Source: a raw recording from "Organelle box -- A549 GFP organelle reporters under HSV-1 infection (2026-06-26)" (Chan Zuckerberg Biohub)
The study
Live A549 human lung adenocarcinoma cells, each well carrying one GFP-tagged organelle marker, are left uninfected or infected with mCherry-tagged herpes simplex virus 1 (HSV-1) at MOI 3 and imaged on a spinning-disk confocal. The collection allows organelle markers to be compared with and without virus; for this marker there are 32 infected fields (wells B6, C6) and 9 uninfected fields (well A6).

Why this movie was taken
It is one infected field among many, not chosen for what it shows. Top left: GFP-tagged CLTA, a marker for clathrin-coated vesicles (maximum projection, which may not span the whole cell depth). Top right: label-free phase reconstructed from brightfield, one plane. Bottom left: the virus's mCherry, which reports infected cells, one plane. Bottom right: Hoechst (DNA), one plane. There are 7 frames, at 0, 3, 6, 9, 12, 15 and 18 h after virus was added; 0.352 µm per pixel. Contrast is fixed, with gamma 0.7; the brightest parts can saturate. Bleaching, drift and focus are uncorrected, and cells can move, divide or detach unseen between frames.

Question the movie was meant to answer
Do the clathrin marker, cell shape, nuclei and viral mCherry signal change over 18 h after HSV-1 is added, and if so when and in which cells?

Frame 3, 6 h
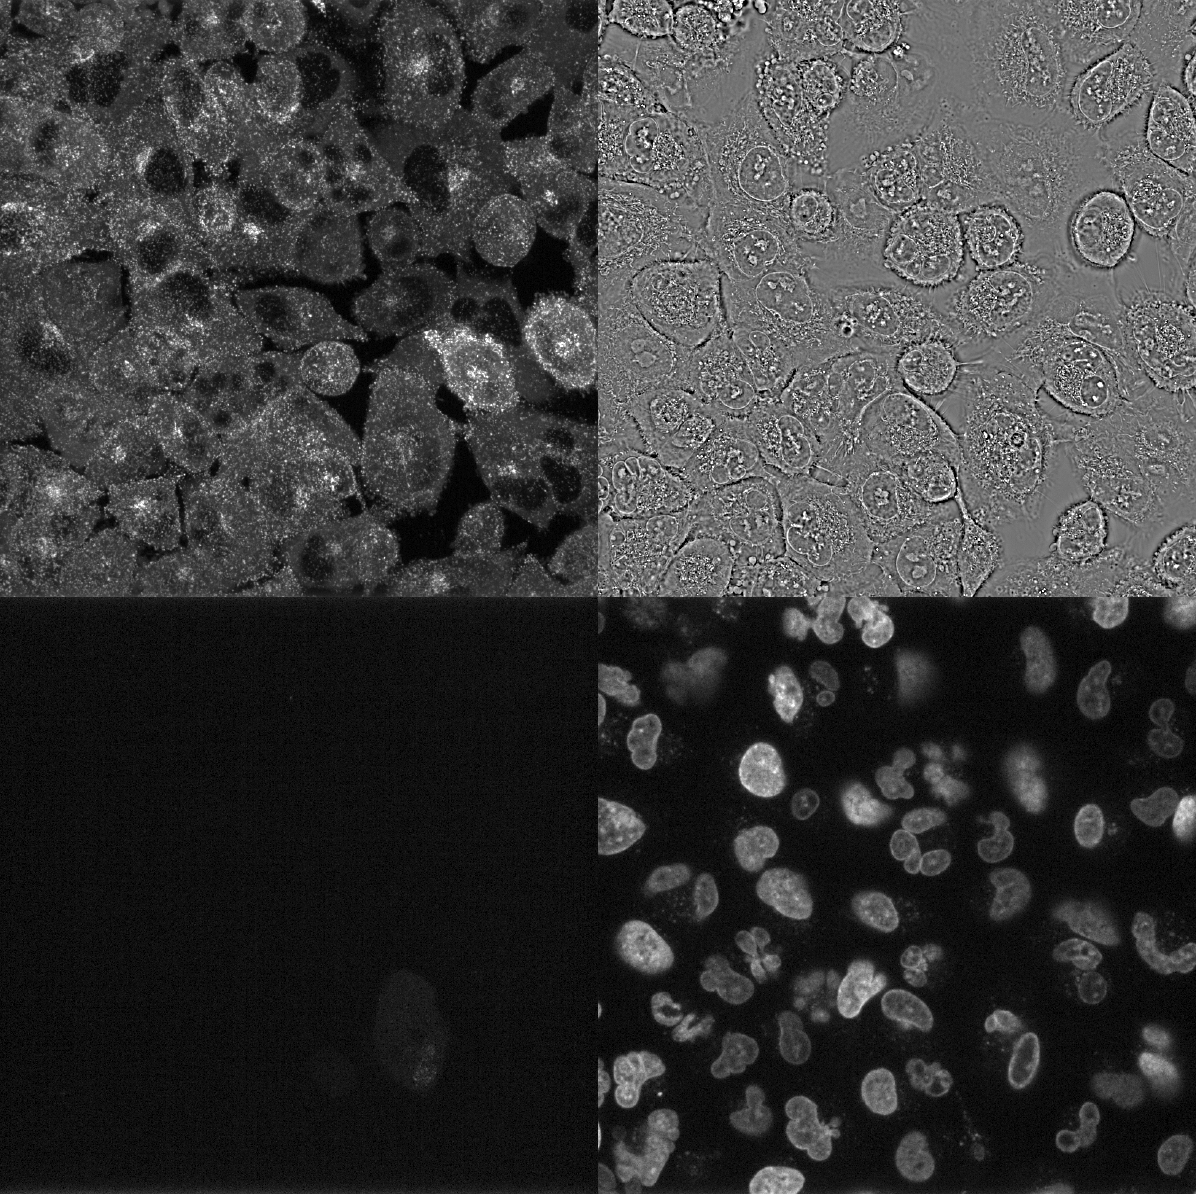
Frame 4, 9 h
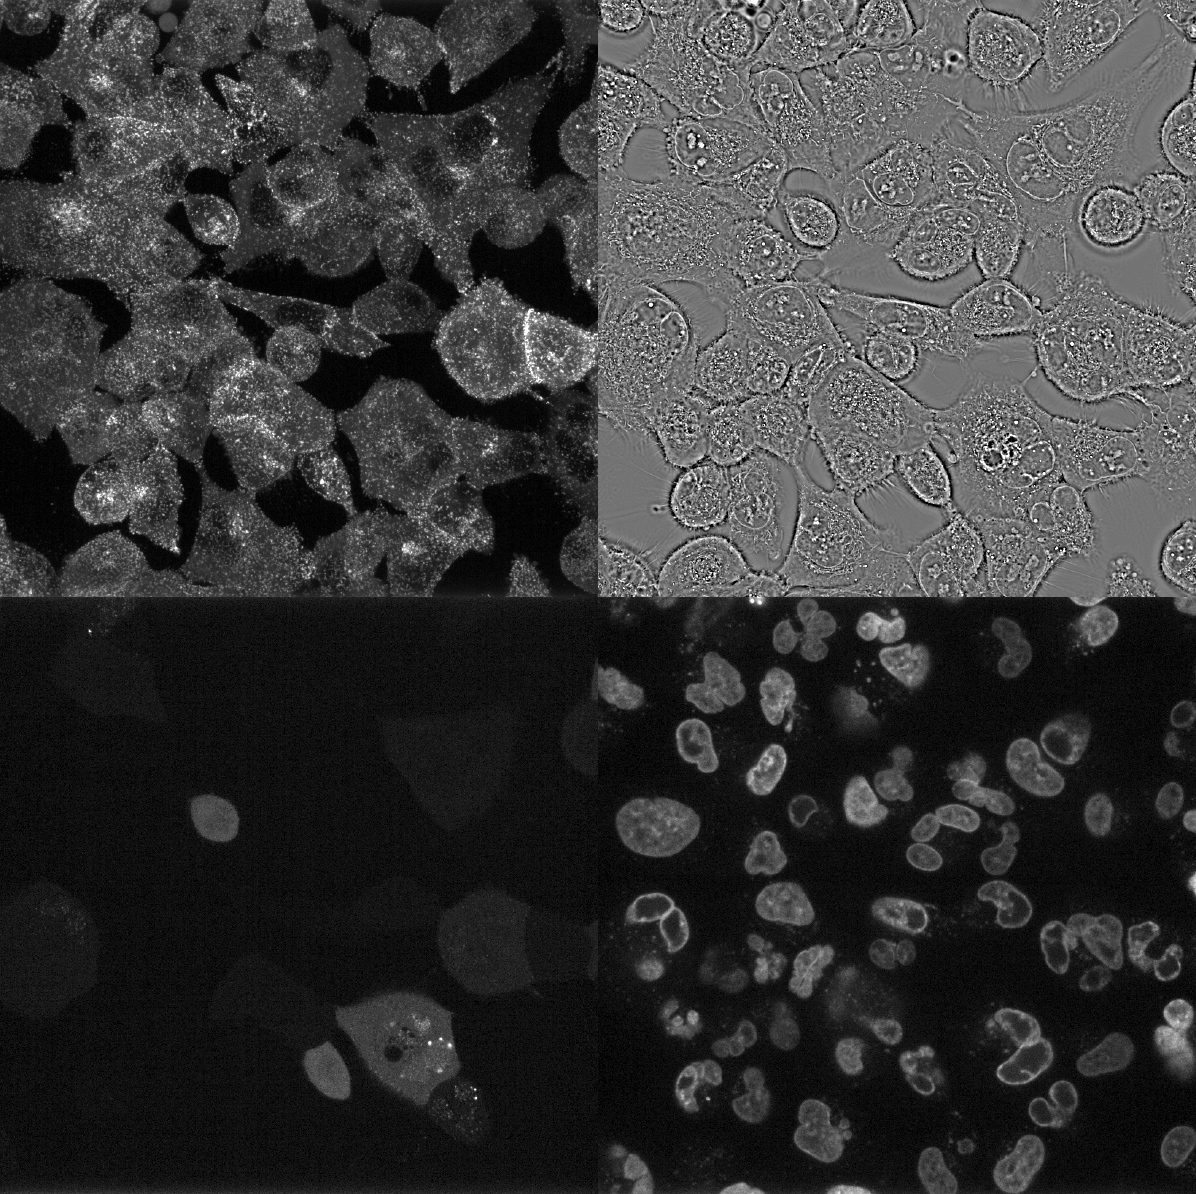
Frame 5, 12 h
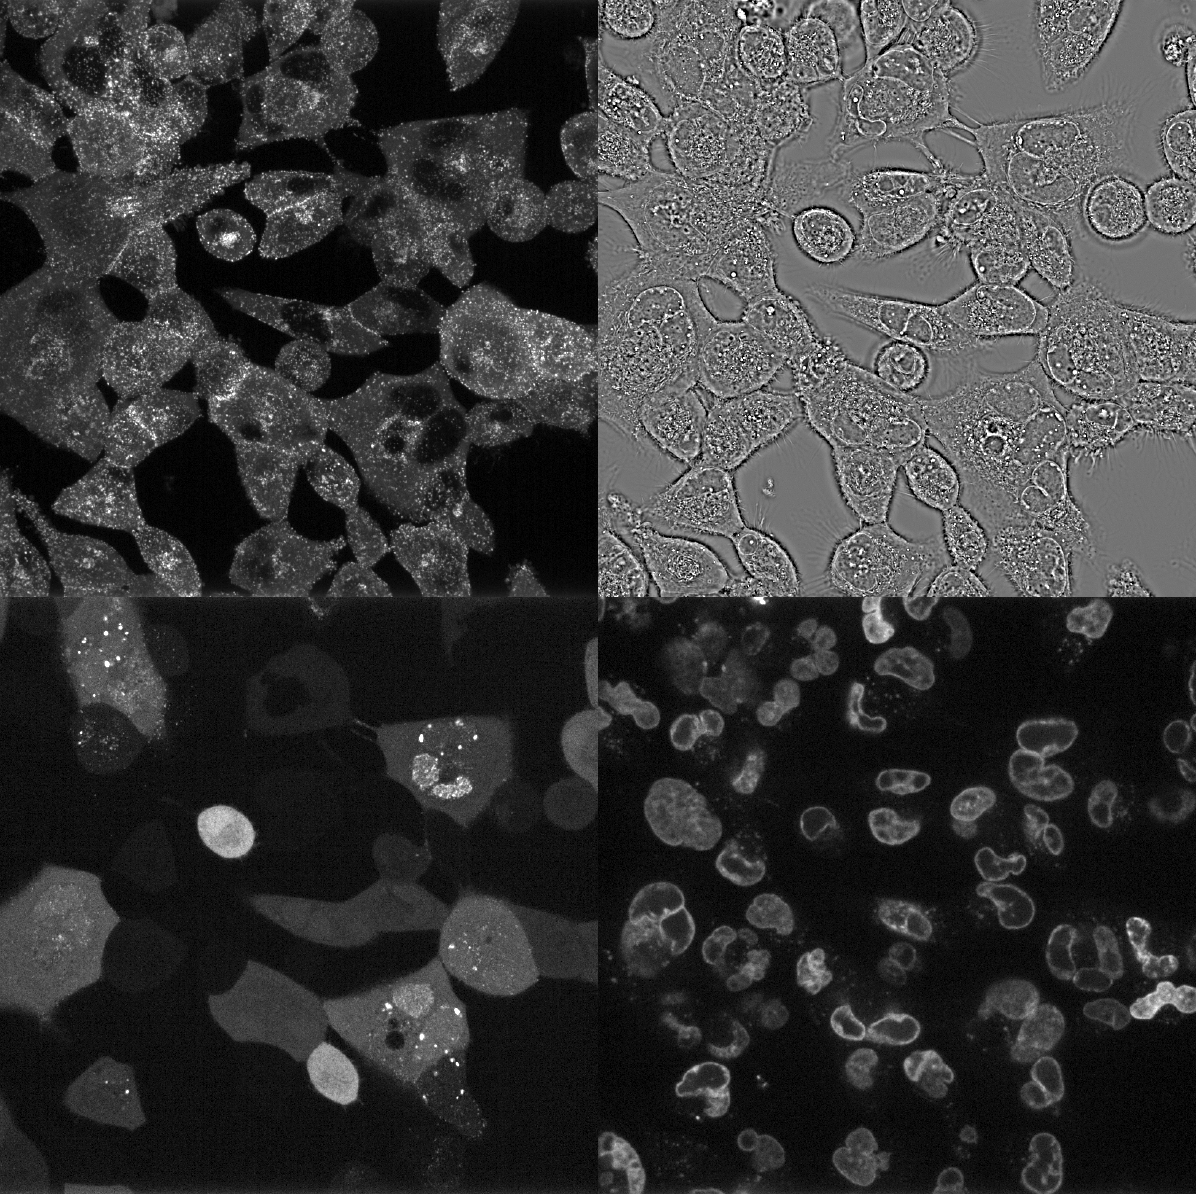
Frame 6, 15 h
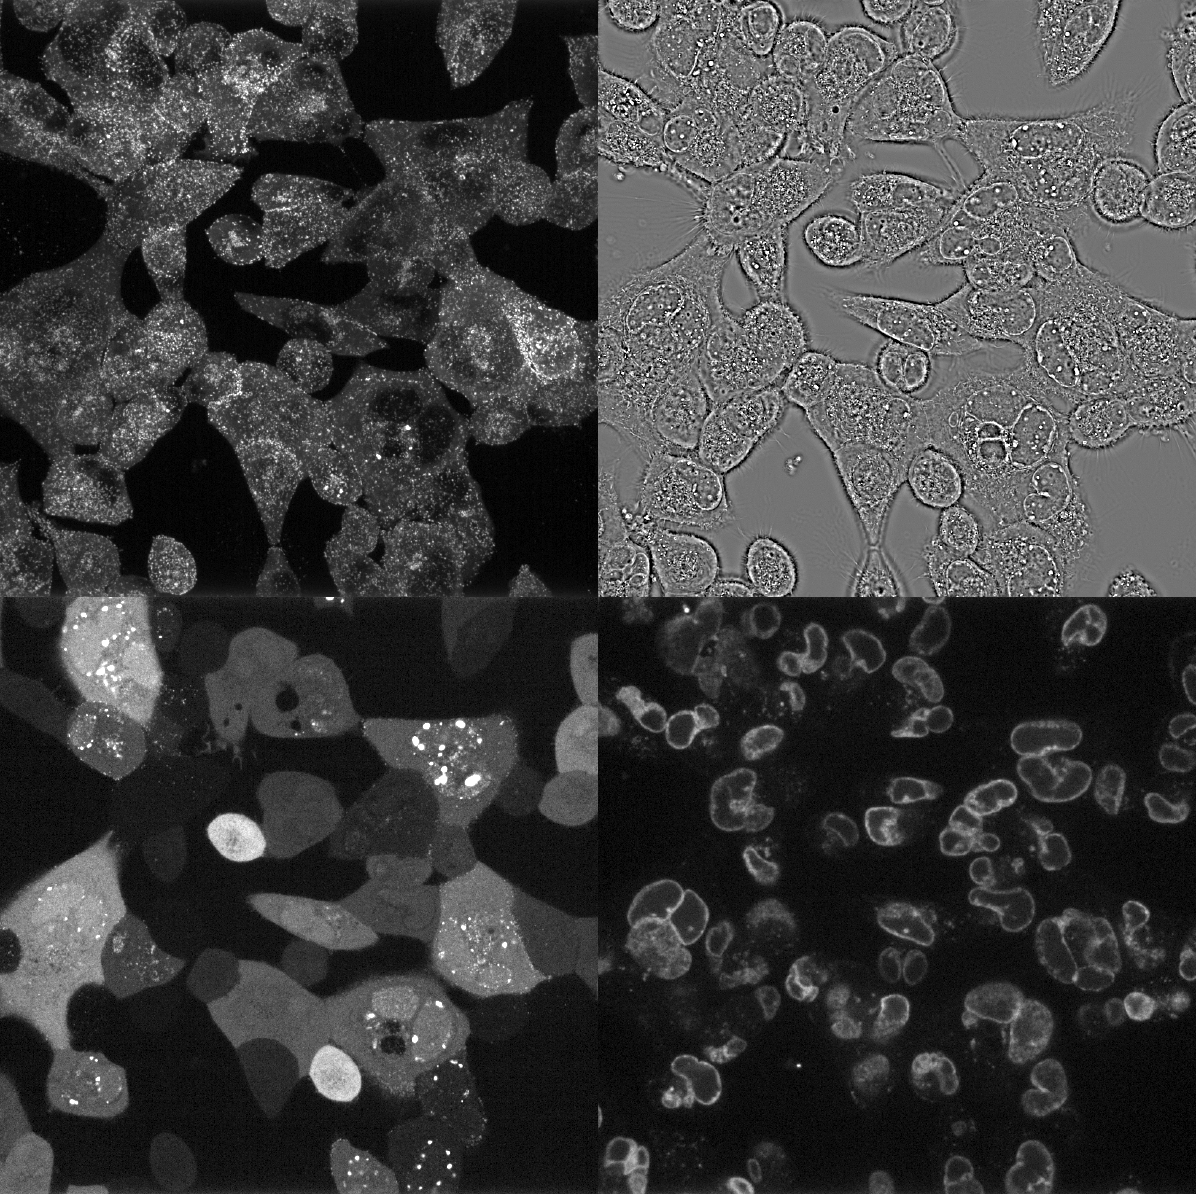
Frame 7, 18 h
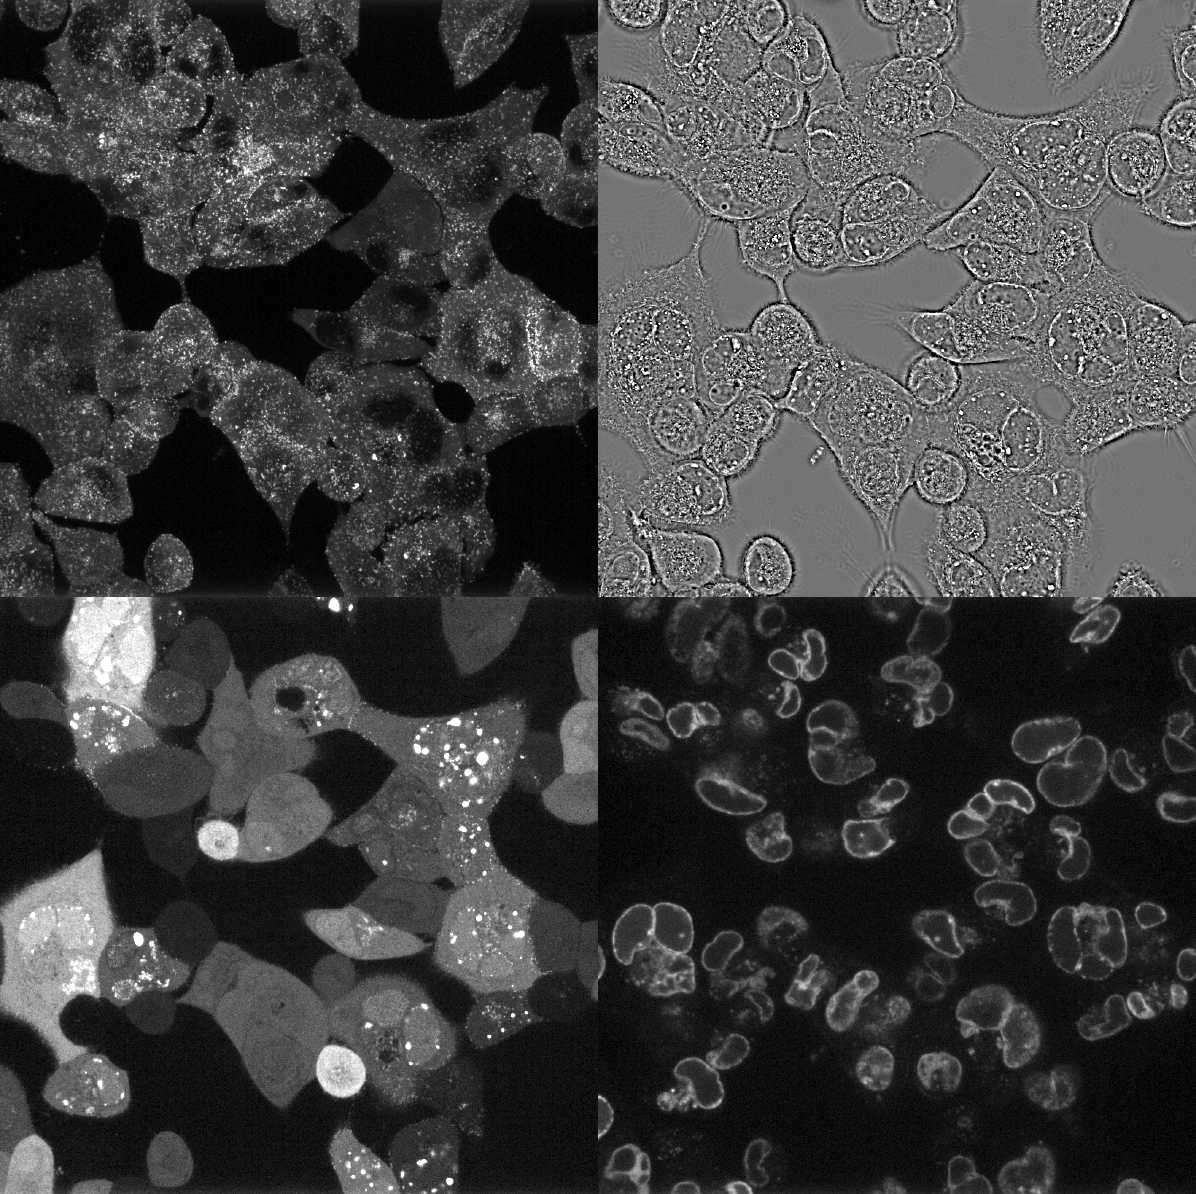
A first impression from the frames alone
Two touching infected cells lose an approximately threefold mCherry step within 3 h. Seen: a sharp brightness boundary between these neighbours at 15 h almost disappears by 18 h, while both outlines and the large cell's nuclear puncta remain recognisable. The large cell's cytoplasm looks no brighter at 18 h, and perhaps dimmer, as its neighbour rises; mixing of a shared pool predicts this better than independent catch-up does. Known: HSV-1 glycoproteins can fuse cells, though many strains make few syncytia. Inference: the cytoplasms may have become continuous.

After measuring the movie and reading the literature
Infected neighbours probably merge into one mCherry-filled compartment
Between 15 and 18 hours after herpes virus was added, 7 of 37 measured pairs of touching infected cells, two of them in this movie, lost most of the red-brightness step between them, most likely because the cells fused, which this virus is already known to do.

The deciding tests for fusion (a membrane dye, photobleaching across the border, frames minutes apart) cannot be run on this archive, and the one prediction that could be checked failed: the brighter cells did not dim. What follows is therefore an inference at about 0.75.

The first reader saw a threefold mCherry step vanish between two infected cells from 15 to 18 h. The loss is real, but cells and times need correcting. The vacuolated cell A and angular cell B were already nearly level by 15 h (1.87x at 12 h, 1.11x at 15 h). From 15 to 18 h B lost its sharp step with the triangular cell C (4.2x to 1.02-1.04x at the border, 1.41x at C's thin tip) and most of its step with the round cell E (3.6x to 1.3-1.4x).

C rose from 45 to 166 while B rose from 185 to 201 and non-nuclear A from 185 to 191. Sharing the existing content predicts 170, against 197 measured. Mixing needs ongoing synthesis to fit, and one optical plane cannot show conservation.

I then listed 37 touching pairs with at least a 1.5-fold step at 15 h in four infected fields. Seven ended at 1.32x or below, 30 at 1.64x or above: 2 of 10 here, 4 of 10 in C_6_11, 1 of 8 in C_6_6 and 0 of 9 in B_6_4. The list was made by eye and some pairs share a cell. In none of the seven did the bright side fall. Nine of the 30 persisting pairs also had a dim cell that at least doubled, so catch-up is a live rival (0.15). Favouring fusion, C and E converged on the same neighbour at once, the B/C border step vanished, C's nucleus stayed in place and filled evenly (163 against 166 in cytoplasm), and one C_6_11 pair reached 328/315 from 324/115 with its bright side unchanged. A dark band at E's border and C's phase outline remain.

mCherry is one plane, so overlap in depth is possible (0.08). Display, saturation and focus are unlikely because neighbouring steps persist in the same frames, including A against its lower-right neighbour and B against the bright round cell. GFP projection plays no part in the measurement, but three-hour sampling hides the events themselves.

No paper accompanies the record. The nearest opened, PMC5962101, already describes HSV-1 syncytia, rare with wild-type virus and common with certain mutations or salubrinal. What remains is a live, pair-by-pair example in A549, useful mainly as a caution when mCherry is used to time infection cell by cell. The uninfected control has no mCherry and cannot test it.

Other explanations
Independent catch-up by late-expressing cells: about 0.15. For: bright cells do not fall, and in 9 of 30 persisting pairs the dim cell also at least doubled (up to x9.9, with the step falling 22.5x to 4.7x), so neither C's rise nor the speed of step loss is diagnostic. Against: C and E converge on B together, the B/C border step vanishes, and pairs end near 1 rather than spread across 1.3-1.6.
Overlap of cells in depth in a single mCherry plane (B over or under C/E): about 0.08. For: some dim cells in C_6_11 lie inside a bright cell's outline. Against: C's nucleus stays in place, seen in Hoechst and in the mCherry plane. A section thick enough to mix both cells is not excluded.
Focus, saturation, display: about 0.02. Against: nearby steps persist in the same frames.
Wrong cell match: low for C and E; higher for a few fast-moving cells in C wells.

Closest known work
Nearest: PMC5962101 (opened, passages only). Same: HSV-1-infected cells fuse within 12-18 h; fusion is called rare in HSV-1 infections, made common by mutations in gB, gK, UL20 or UL24, or by salubrinal with wild-type virus. Differs: fixed Vero cells scored by ZO-1 and nuclei; the passages read show no live mCherry step loss and no A549.
PMC12499918 (opened, passages): HSV-1 evolves syncytial variants in Vero culture, with an EGFP-marked virus. Differs: mutants, plaque and nucleus counts.
PMC10892784 (opened, passages): strain ANG makes syncytia through gB. Differs: virus-free fusion assay.
PMC13556964 (opened, passages): review of syncytium-forming HSV-1.
PMC5671993 (opened, passages): live mCherry HSV-1 in Vero; onset differs by over 3 h between cells, so unequal neighbours are expected. Its reporter is nuclear-localised; no fusion described in the passages read.
PMC4431828 (abstract only): VZV is fusogenic and passes GFP into axons; another virus and target.
Left as new: only a live, pair-by-pair count of step loss in A549.

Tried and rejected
Fold rise of the dim cell as a test of fusion: rejected.
Conservation test: came out against simple mixing; one plane and changing areas make it weak.
Automatic watershed matching: mis-matched moving cells, not used.
First hand-placed pairs: several ROIs fell off target; replaced by the 37-pair list with overlays. That list was chosen by eye, not blind, is not every contact, and pairs sharing a cell are not independent; two ROIs may include nuclei (the C_6_11 pair ending at 0.80x).
One C_6_6 pair went 3.83x to 2.50x and is counted as persisting, although it looked like merging in a check (4.09x to 1.69x), so such values depend on ROI placement.
A C_6_11 pair that joined into one outline (1.23x to 0.85x) is left out because its starting step was below 1.5x.

